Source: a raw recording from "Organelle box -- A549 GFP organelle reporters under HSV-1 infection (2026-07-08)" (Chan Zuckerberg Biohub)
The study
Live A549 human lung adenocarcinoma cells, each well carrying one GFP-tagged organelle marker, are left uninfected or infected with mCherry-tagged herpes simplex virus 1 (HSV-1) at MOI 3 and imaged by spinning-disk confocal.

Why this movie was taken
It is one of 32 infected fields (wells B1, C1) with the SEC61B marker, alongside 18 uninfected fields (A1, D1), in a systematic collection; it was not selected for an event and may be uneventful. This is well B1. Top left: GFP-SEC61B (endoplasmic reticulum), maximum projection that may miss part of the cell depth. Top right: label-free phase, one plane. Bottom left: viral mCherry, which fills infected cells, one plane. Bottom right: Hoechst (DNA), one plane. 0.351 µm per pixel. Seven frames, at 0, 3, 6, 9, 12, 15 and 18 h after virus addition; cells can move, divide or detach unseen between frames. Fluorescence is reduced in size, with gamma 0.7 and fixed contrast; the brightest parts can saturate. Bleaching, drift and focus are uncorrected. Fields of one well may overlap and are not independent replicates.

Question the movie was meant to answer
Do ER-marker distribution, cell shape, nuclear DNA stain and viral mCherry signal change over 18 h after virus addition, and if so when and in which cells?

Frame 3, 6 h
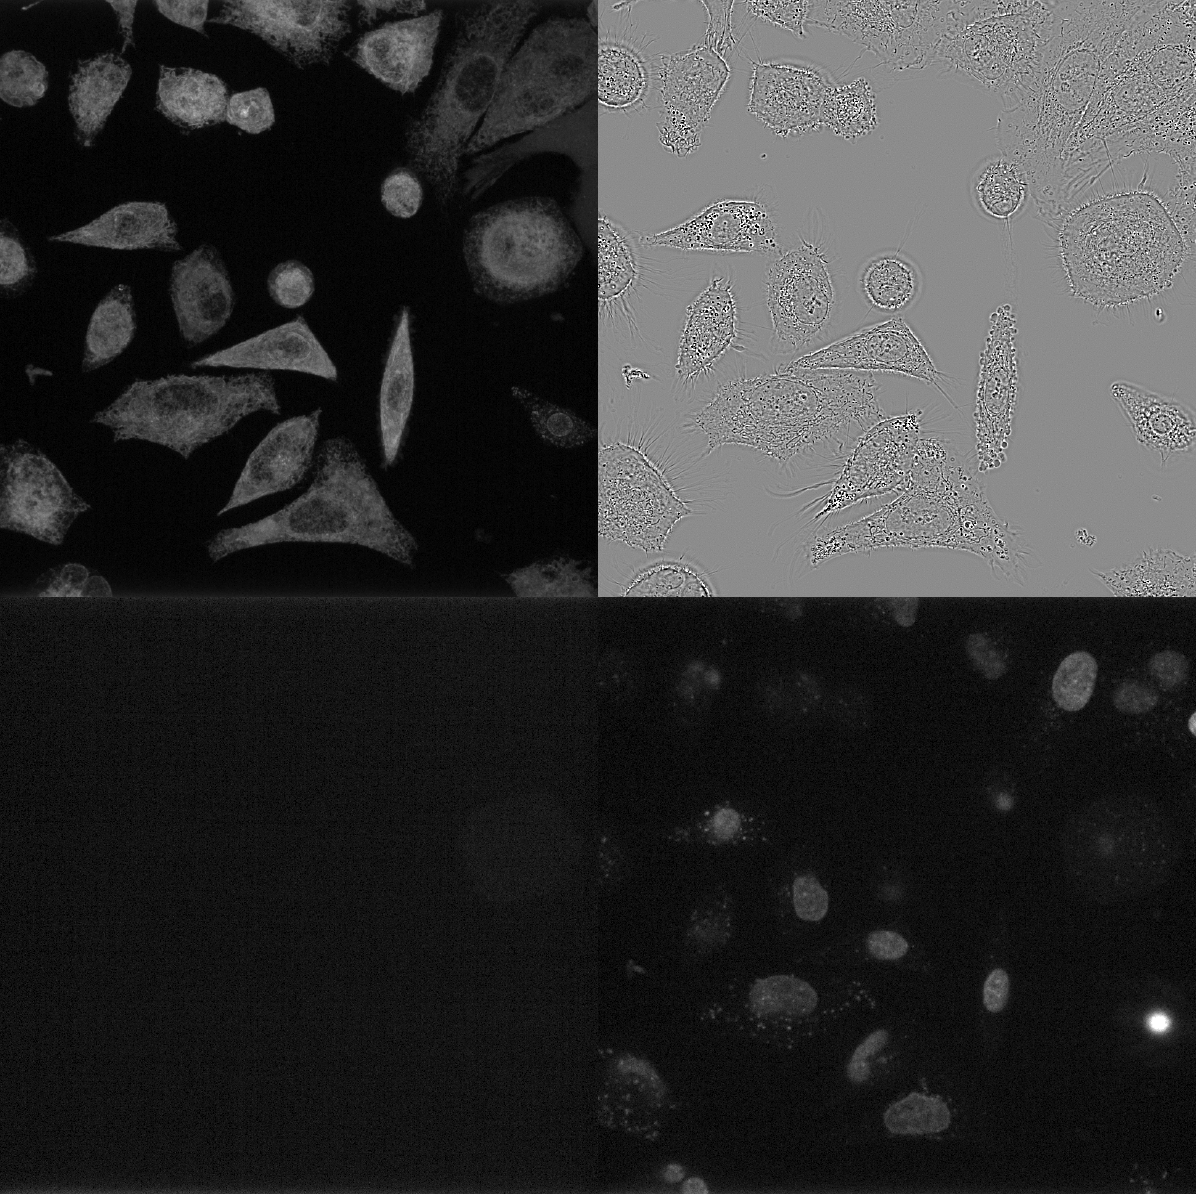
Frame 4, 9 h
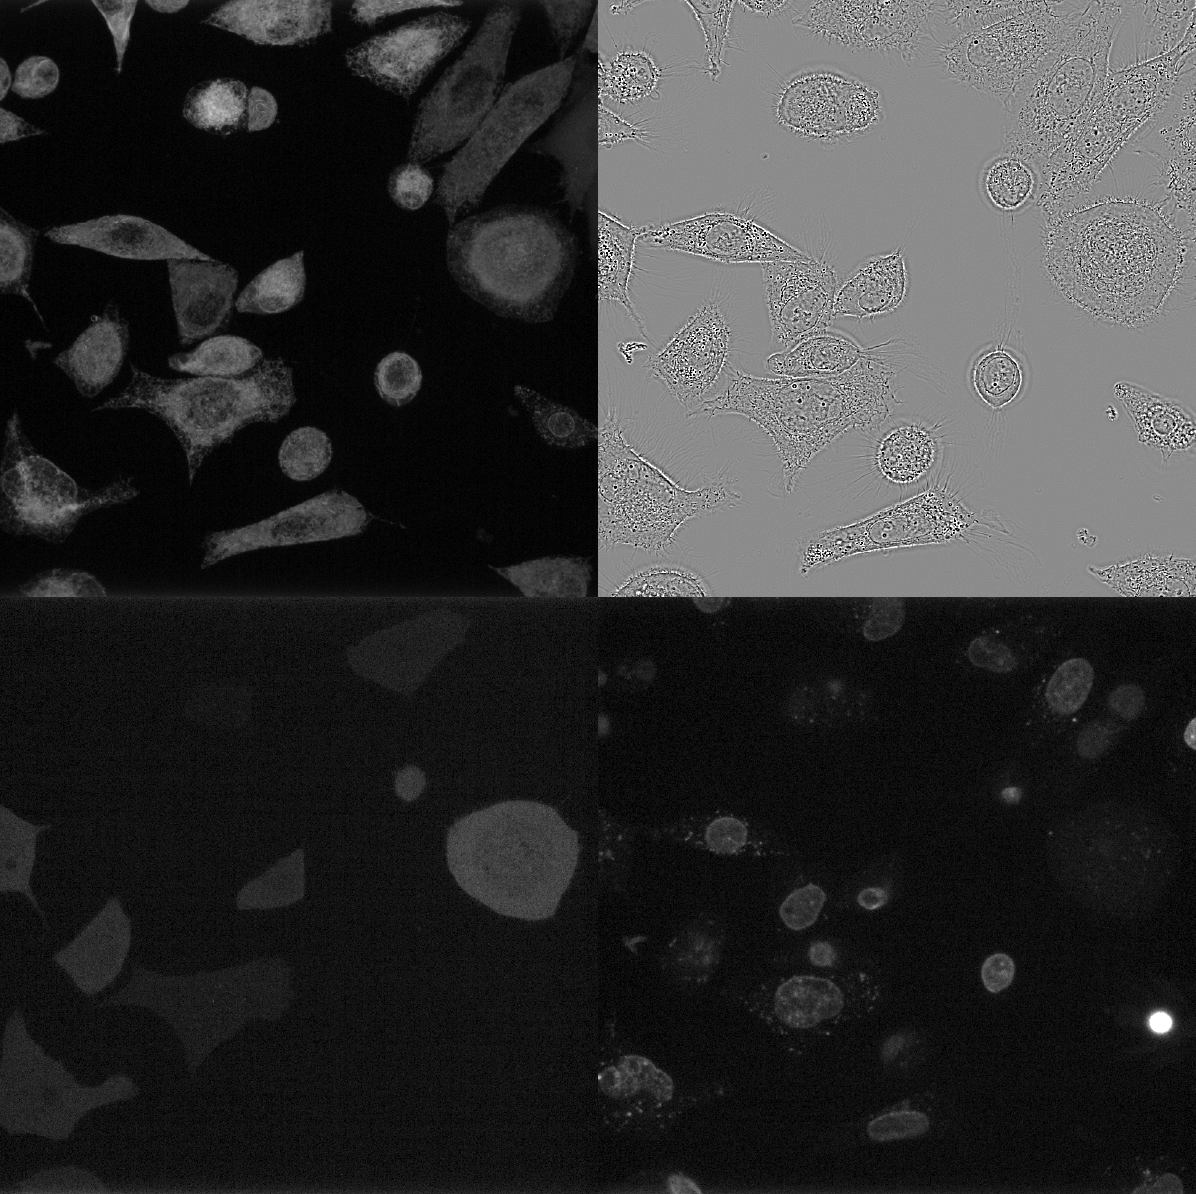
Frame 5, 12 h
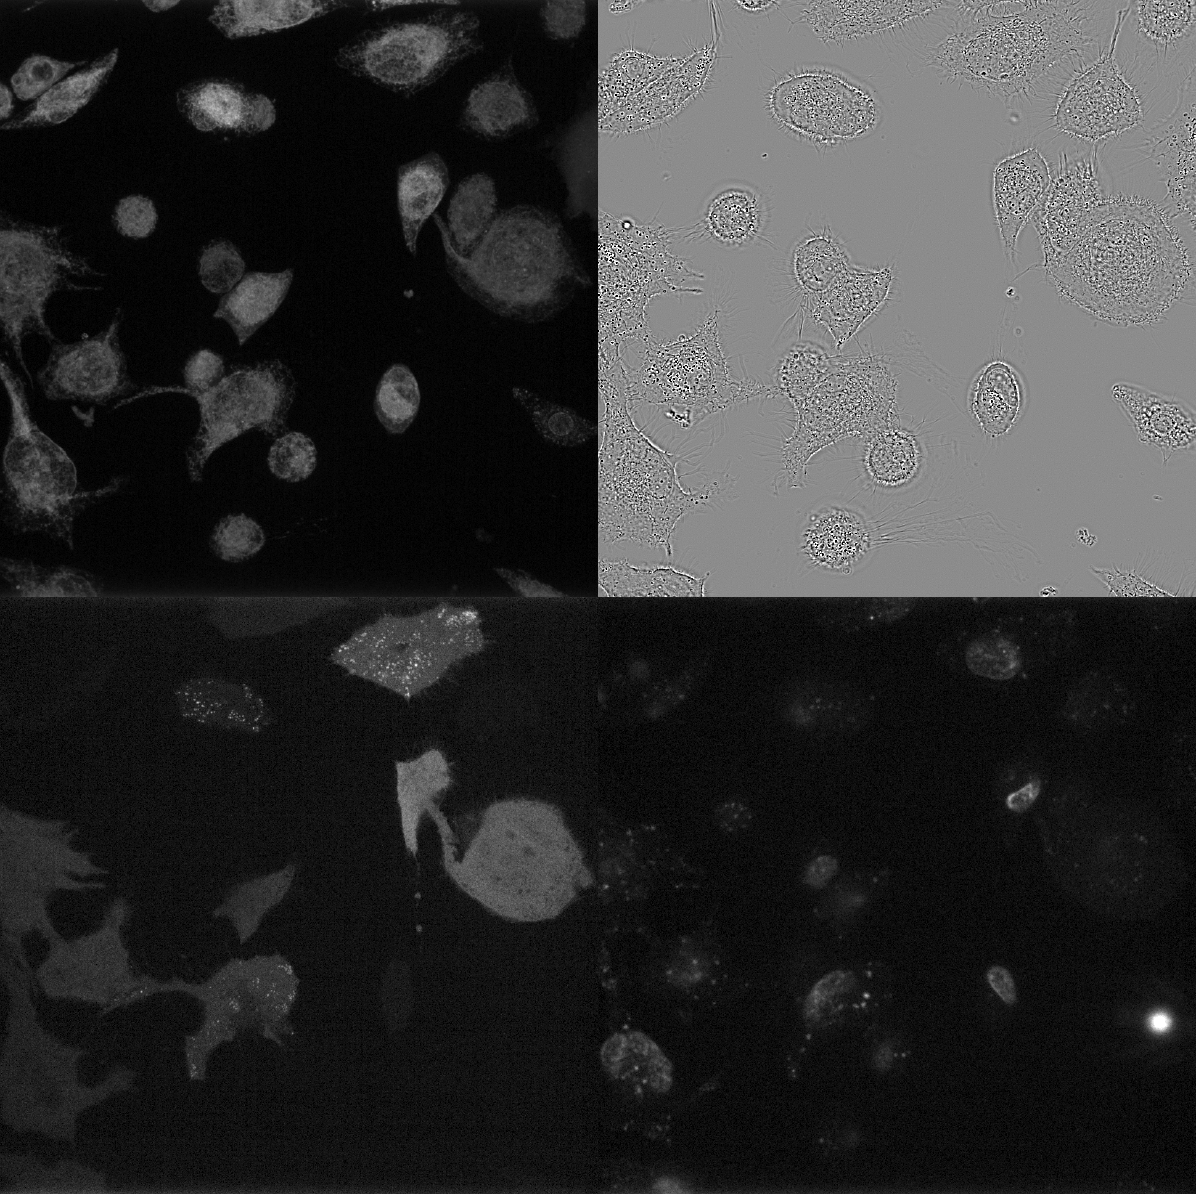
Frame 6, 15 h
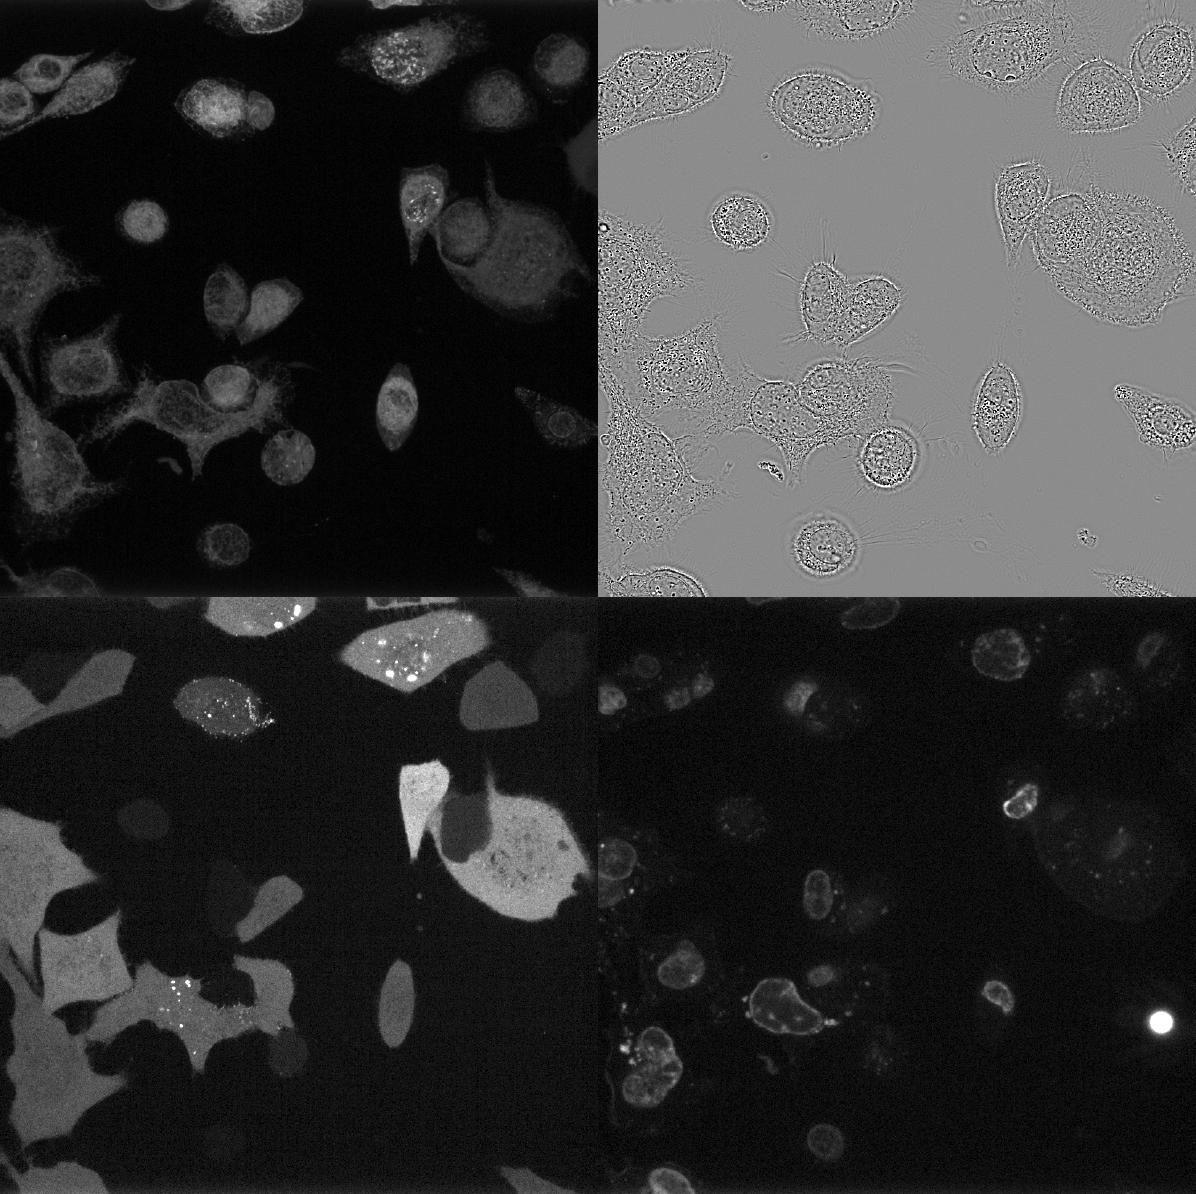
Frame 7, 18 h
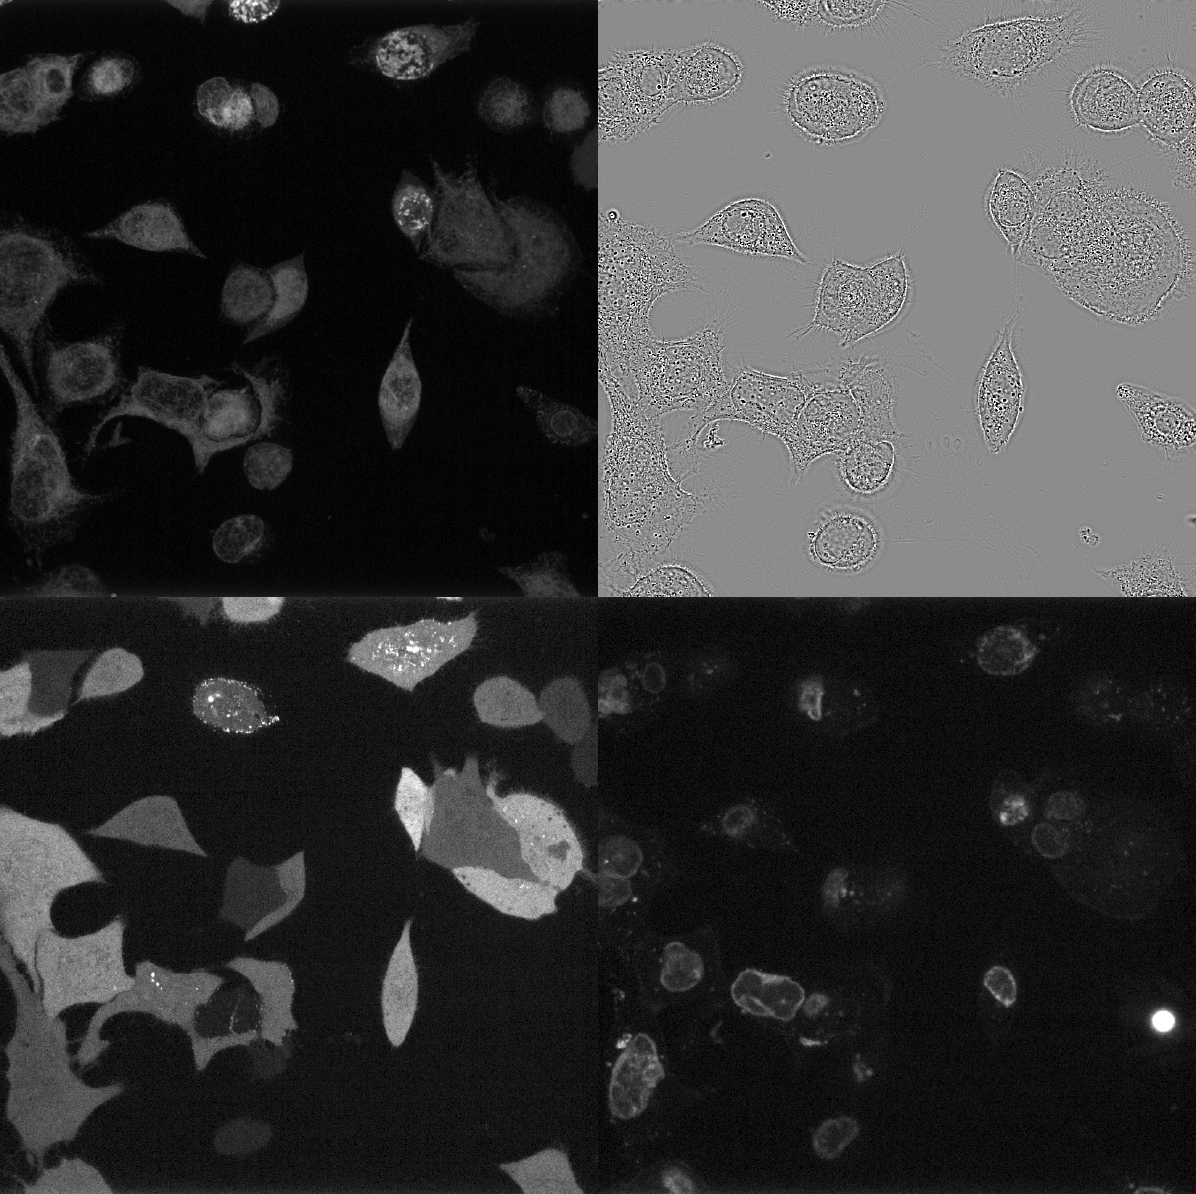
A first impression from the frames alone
MCherry puncta form in a minority of cells, coarsen, then become finer again in one. Seen: puncta are absent at 9 h and bright at 12 h. In the flat cell they are fewer and larger at 15 h, then smaller and more numerous at 18 h. The oval cell and lower flat cell also have larger spots at 15 h than at 12 h, while equally bright neighbours stay diffuse. Known: mCherry resists lysosomal degradation and can accumulate there. Inference: autophagic or endolysosomal capture with merging and fission, or viral assemblies. A focus change is a live alternative for the reversal.

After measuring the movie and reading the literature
Red viral spots appear in some infected cells
In about a quarter of infected lung cells counted, the red viral signal forms bright spots, and the larger ones lie over the nucleus more often than chance predicts, so they may be clumps of viral protein rather than cell waste compartments.

The tests that would settle this cannot be run: mCherry was recorded in one plane, the record does not say what it is fused to, and no organelle or capsid marker was imaged with it. What follows separates what is seen from what is not tested.

Bright mCherry puncta do form in some infected cells. The flat cell has none at 9 h, when diffuse signal is visible, and 84 at 12 h. Puncta occur in a minority of cells in all three other infected movies opened and in neither uninfected movie. At 18 h, 25 of 90 mCherry-positive nuclei in four fields carry at least two spots, with little relation to diffuse brightness beyond few in the dimmest quartile.

The larger spots lie over nuclei more often than chance, which the first reader did not notice. After edge filtering, 79 of 87 are over nuclei at 15 h, against 56 expected for random positions in the same cells; at 18 h, 80 of 93 against 61. This is not uniform: the main movie has no excess at 18 h (13 of 18, 12.6 expected), and the oval cell and one cell in C1_0 have most large spots outside the nucleus. Looser detectors diluted or reversed the result.

The size history is real as appearance but not as a process. Median spot area rises then falls in 8 of 11 spotted cells, though not in the oval cell, and the intensity-weighted area falls from 15 to 18 h in only 6 of 11. In the main movie, fixed debris indicates that 12 h was at a different focus from 15 and 18 h. The share of spot signal over nuclei rises and then falls together in all four fields, as a shared plane change or shared infection clock could produce. In the flat cell, foci cannot be matched in position between frames. A single slice could therefore have produced the apparent coarsening; the debris does not show a shift that would explain the reversal. GFP is a maximum projection, so its relation to the foci is only indirect.

The likeliest account, about even odds, is tagged viral protein gathering in nuclear foci. Fluorescent VP26 fusions do this in a subset of cells (PMC3432071), and VP26-mCherry occupies chromatin-poor nuclear space (PMC8673650). Lysosomal capture is unlikely for most large foci but open for the small extranuclear puncta. What is left as new is at most the cell type and a reporter described as filling the cell. The practical value is a caution: this mCherry signal is not purely diffuse.

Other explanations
1. Unfused or cleaved mCherry in virus-induced nuclear inclusions: about 20%; not separable here. 
2. Autophagic or endolysosomal capture: about 15% for large spots; about 35-40% for small extranuclear puncta, which remain untested. At 15-18 h 14-16% of extranuclear spots had a Hoechst dot v 3% nearby (n=36, 44), weakly for this rival. 
3. Vesicles above, below or invaginated into nuclei: about 15%; slice depths are undocumented. 
4. Artefact (noise, hot pixels, bleed): under 3% for the presence of puncta. 
5. Focal plane or section change as main cause of the apparent 12-15 h coarsening: about 60%; of the 15-18 h reversal: about 50%. For: debris index in the main movie; shared timing across fields. Against: debris shows no 15-18 h shift; saturated-Hoechst counts in other fields do not give a usable focus index; Hoechst edge dip at 12 h absent in C1_7 and A1_6. Shared timing also fits a common infection clock. 
6. True merging then fission: about 15%; not trackable at 3 h.

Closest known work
Nearest, opened in passages: PMC3432071. HSV-1 with fluorescent VP26 forms nuclear aggregates in a fraction of nuclei that grows with time (one GFP strain in Vero: 25% at 6 h, 70% by 10 h; few for untagged parent by 12 h), depending on tag and cell type; by EM, amorphous material without capsids inside. Same: bright nuclear foci in a subset of infected cells, plus cytoplasmic dots. Differs: known capsid fusion, fixed cells at each time, other cell lines. 
PMC8673650 (opened in passages): live VP26-mCherry and Hoechst on a spinning disk; capsids in chromatin-empty regions at 4-12 h. Same dye and fluorophore; differs in resolving individual capsids. 
PMC2913958, PMC3116869, PMC7948757, PMC12716837: abstracts only. 
Left as new: at most A549 cells, and a time course with a reporter described as cell-filling; whether it is a capsid fusion is unknown.

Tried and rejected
Median-background detector counted cell edges and gave fewer large spots over nuclei than expected (0.34 v 0.46 at 15 h); rejected for edge hits. Opening-based detector without edge filter gave weak pooled excess (125 of 262 v 106 at 15 h, 108 of 285 v 103 at 18 h). The excess is clear only with edge filtering, so it depends on the filter. The mask-shift comparison (91% to 34%) overstates the effect because shifted masks leave the cell; the same-cell null of a check (expected 65%) replaces it. Nine hand-picked cells (68 of 75 v 36 at 15 h, 58 of 66 v 34 at 18 h) were chosen for having foci and left out the oval cell and rightC0, which go against. Small spots in those cells were also nuclear-enriched (56 of 73 v 37), so size does not cleanly separate locations. mCherry edge sharpness and saturated-Hoechst counts failed as focus indices across fields. An earlier statement of mine that the coarse-then-fine pattern had no second example was wrong. A check gave no output and was rerun as 18. GFP granularity slightly higher in spotted nuclei (0.205 v 0.174, p=0.006); not pursued.

